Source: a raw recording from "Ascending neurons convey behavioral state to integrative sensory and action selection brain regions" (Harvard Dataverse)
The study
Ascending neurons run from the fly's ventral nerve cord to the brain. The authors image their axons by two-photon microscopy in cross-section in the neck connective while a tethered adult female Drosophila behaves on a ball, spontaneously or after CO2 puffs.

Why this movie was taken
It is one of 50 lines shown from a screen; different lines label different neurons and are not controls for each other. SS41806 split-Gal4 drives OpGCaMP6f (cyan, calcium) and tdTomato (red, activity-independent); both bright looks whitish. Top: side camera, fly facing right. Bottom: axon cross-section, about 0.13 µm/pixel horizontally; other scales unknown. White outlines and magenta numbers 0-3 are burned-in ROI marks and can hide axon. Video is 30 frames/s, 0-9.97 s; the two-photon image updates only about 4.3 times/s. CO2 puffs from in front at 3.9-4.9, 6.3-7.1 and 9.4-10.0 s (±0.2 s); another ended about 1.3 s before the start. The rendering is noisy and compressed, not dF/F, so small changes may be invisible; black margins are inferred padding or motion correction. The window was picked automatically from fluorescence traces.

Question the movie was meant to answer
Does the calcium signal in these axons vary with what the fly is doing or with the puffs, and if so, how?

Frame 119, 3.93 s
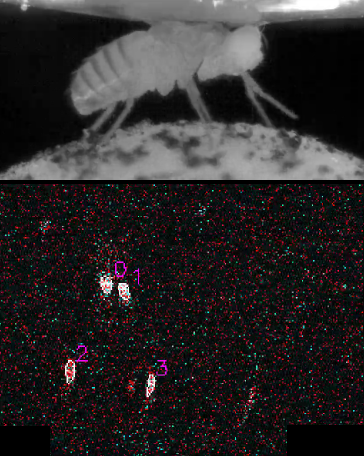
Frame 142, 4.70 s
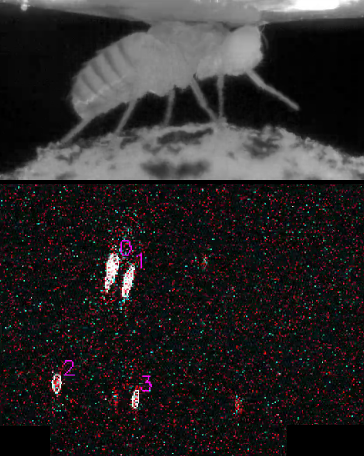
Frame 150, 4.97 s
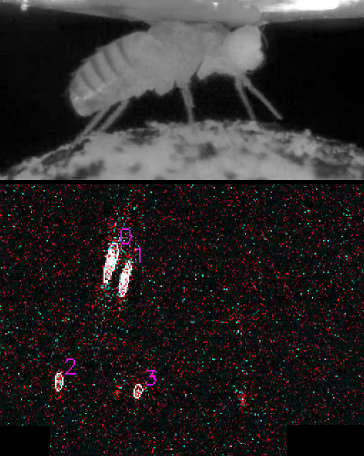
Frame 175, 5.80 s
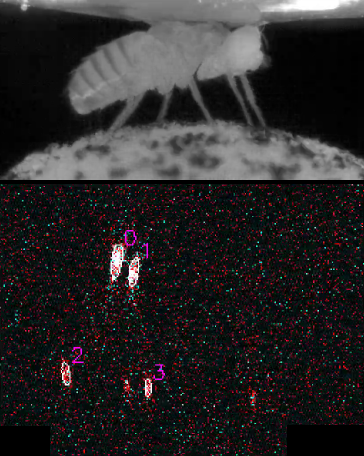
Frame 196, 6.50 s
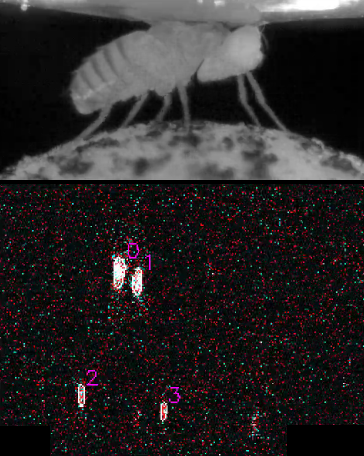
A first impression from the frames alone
Axons 2 and 3 gain GCaMP signal together around every puff and its avoidance reaction, but not during ordinary walking. Seen: both profiles are mainly tdTomato while the fly stands (to about 1 s) or walks without a puff (1.1-3.7 s, 8.1-9.3 s). They whiten modestly around the first puff and more clearly around the second and third, with no matching change in tdTomato. Inference: this is probably a calcium signal for the puff, for backward stepping or for an evasive action, rather than for locomotion in general. The puff-free pivot near 2.45 s brought no rise, which slightly favours the puff or true retreat over turning. Cautions: there are only three events, the display is noisy and saturating, tissue moves at the same times, and the outlines cover much of these small profiles.

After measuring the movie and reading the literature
Two fly neck axons brighten around CO2 puffs
In this ten-second clip of one fly, two small axons running from the nerve cord to the brain show more calcium signal around each of three gas puffs (3 of 3), but the fly also backed up each time, so puff and retreat cannot be told apart.

Limits first. This is one fly, one ten-second excerpt, three puffs. The tests that would identify the cause (puffs without retreat, retreats without puffs, plain air, another animal of this line, raw fluorescence) cannot be run here, and the one attempt to separate puff from retreat failed.

Ascending neurons tell the fly's brain what the body is doing or feeling. In this clip two dim axons, 2 and 3, turn from red towards white when CO2 is blown at the fly. It happens at 3 of 3 puffs in 2 of 2 of these axons. Green relative to red rises about a third (1.37- and 1.34-fold), while activity-independent red does not rise. Random placement of three windows reaches the two-axon effect with p = 0.0002; dropping any one puff leaves it unchanged; in three puff-free movies of other lines the same windows give 0.93-1.11 in six axons. Sliding the pattern gives weaker figures, 0.023 and 0.07. In line SS29893 the method finds a 1.5- to 2-fold rise after a puff.

Several results go against a clean account. Axon 3 rises late at puff 2 (2 of 4 images). Axon 2 is high twice between puffs while the fly walks forward. Single images jump faster than calcium should. One image is raised after a puff-free backward or turning episode. Two faint unlabelled profiles, meant as controls, also rise at puff 3. The axons shift position in puffs, and the bright neighbours rise by 2%.

Could the video processing have made it? The display is noisy, compressed and partly saturated, outlines hide much of these axons, and the clip was picked from fluorescence traces, so size is not quantitative and selection may favour large events. Motion covariates and steady red make a pure artefact unlikely, not impossible.

The cause is untested. The ball turns backwards at every puff; puff and backward models explain the signal equally (R2 0.35, 0.37), forward walking not at all (0.01). Late peaks when the ball is nearly still lean towards the puff, but indicator lag allows retreat (inference).

The source paper already describes such cells: puff-responsive ascending neurons in line SS36112, which do not encode the accompanying backward walking and respond equally to air. Puff and backward-walking regressors were fitted for 50 lines, so SS41806 is probably plotted in Fig. 2d, although not named in the text retrieved. Moonwalker neurons imaged in the connective are the next closest.

So this is a probable, modest new instance of a known response. The authors' whole-trial traces would decide between puff and retreat.

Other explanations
1. Puff-driven (tactile/gust) response, about 40%. For: largest values late in puffs 2 and 3 (6.97, 9.77 s) when the ball is almost still; same paper has puff-responsive ANs. Against: not separable from backing; indicator lag could give late peaks.
2. Backward stepping/avoidance or a mixture, about 40%. For: backward ball motion accompanies 3 of 3 puffs (3.93-4.40, 6.30-6.43, 9.27-9.67 s); backward regressor R2 0.37 vs puff 0.35, jointly t 2.3 and 2.1, correlated 0.68; one higher image after the puff-free episode. Against: no sustained rise there (1 episode).
3. Motion, focus or rendering artefact, about 12%. For: axons shift during puffs; the mean G/R depends on axon 3 outline area (t 3.4); unlabelled profiles rise at puff 3; axons 0/1 up 2%. Against: red does not rise; covariates do not remove the effect.
4. Noise or clip selection, about 5%. For: 43 images, three events, window picked from fluorescence traces. Against: random placement and puff-free movies.
5. General locomotion, about 3%: forward walking R2 0.01.

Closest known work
Nearest: PMC10076225 (opened), SS36112 puff-responsive ANs. Same: ANs in the neck connective rising to CO2 puffs that often elicit backing. Differs: another line; there puff was separated from backward walking and CO2 from air over many events. What is left as new is at most that axons 2/3 of SS41806 do something similar, and that may already be in its Fig. 2d.
PMC6197219 (opened): moonwalker neurons in the connective; MDNs (descending) active before backward walking, dMANs (ascending) with leg push-down. Other cell types.
PMC12222017 (opened; no match for SS41806, SS36112 or puff). PMC11759409 (opened; no match for SS41806).
PMC7605633 (search abstract only): larval ascending neurons for aversive-input-evoked backward locomotion.

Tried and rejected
Tests the claim needs that cannot be run: puff without retreat, retreat without puff over many events, plain-air puffs, a second fly or trial of SS41806, and raw dF/F. Regression to separate puff from backing was run and failed. Hole-filling of outlines lost many images and was replaced by a convex hull checked by eye. Whole-panel brightening rejected: axons 0/1 halo G/R 0.73 vs 0.74. False-alarm test on 3 puff-free movies gave no comparable effect. The unlabelled-profile control was only partly clean: it came out against the claim at puff 3. Ball motion is from one side view by phase correlation, so turning is not separated from backing and large steps may be mis-estimated.

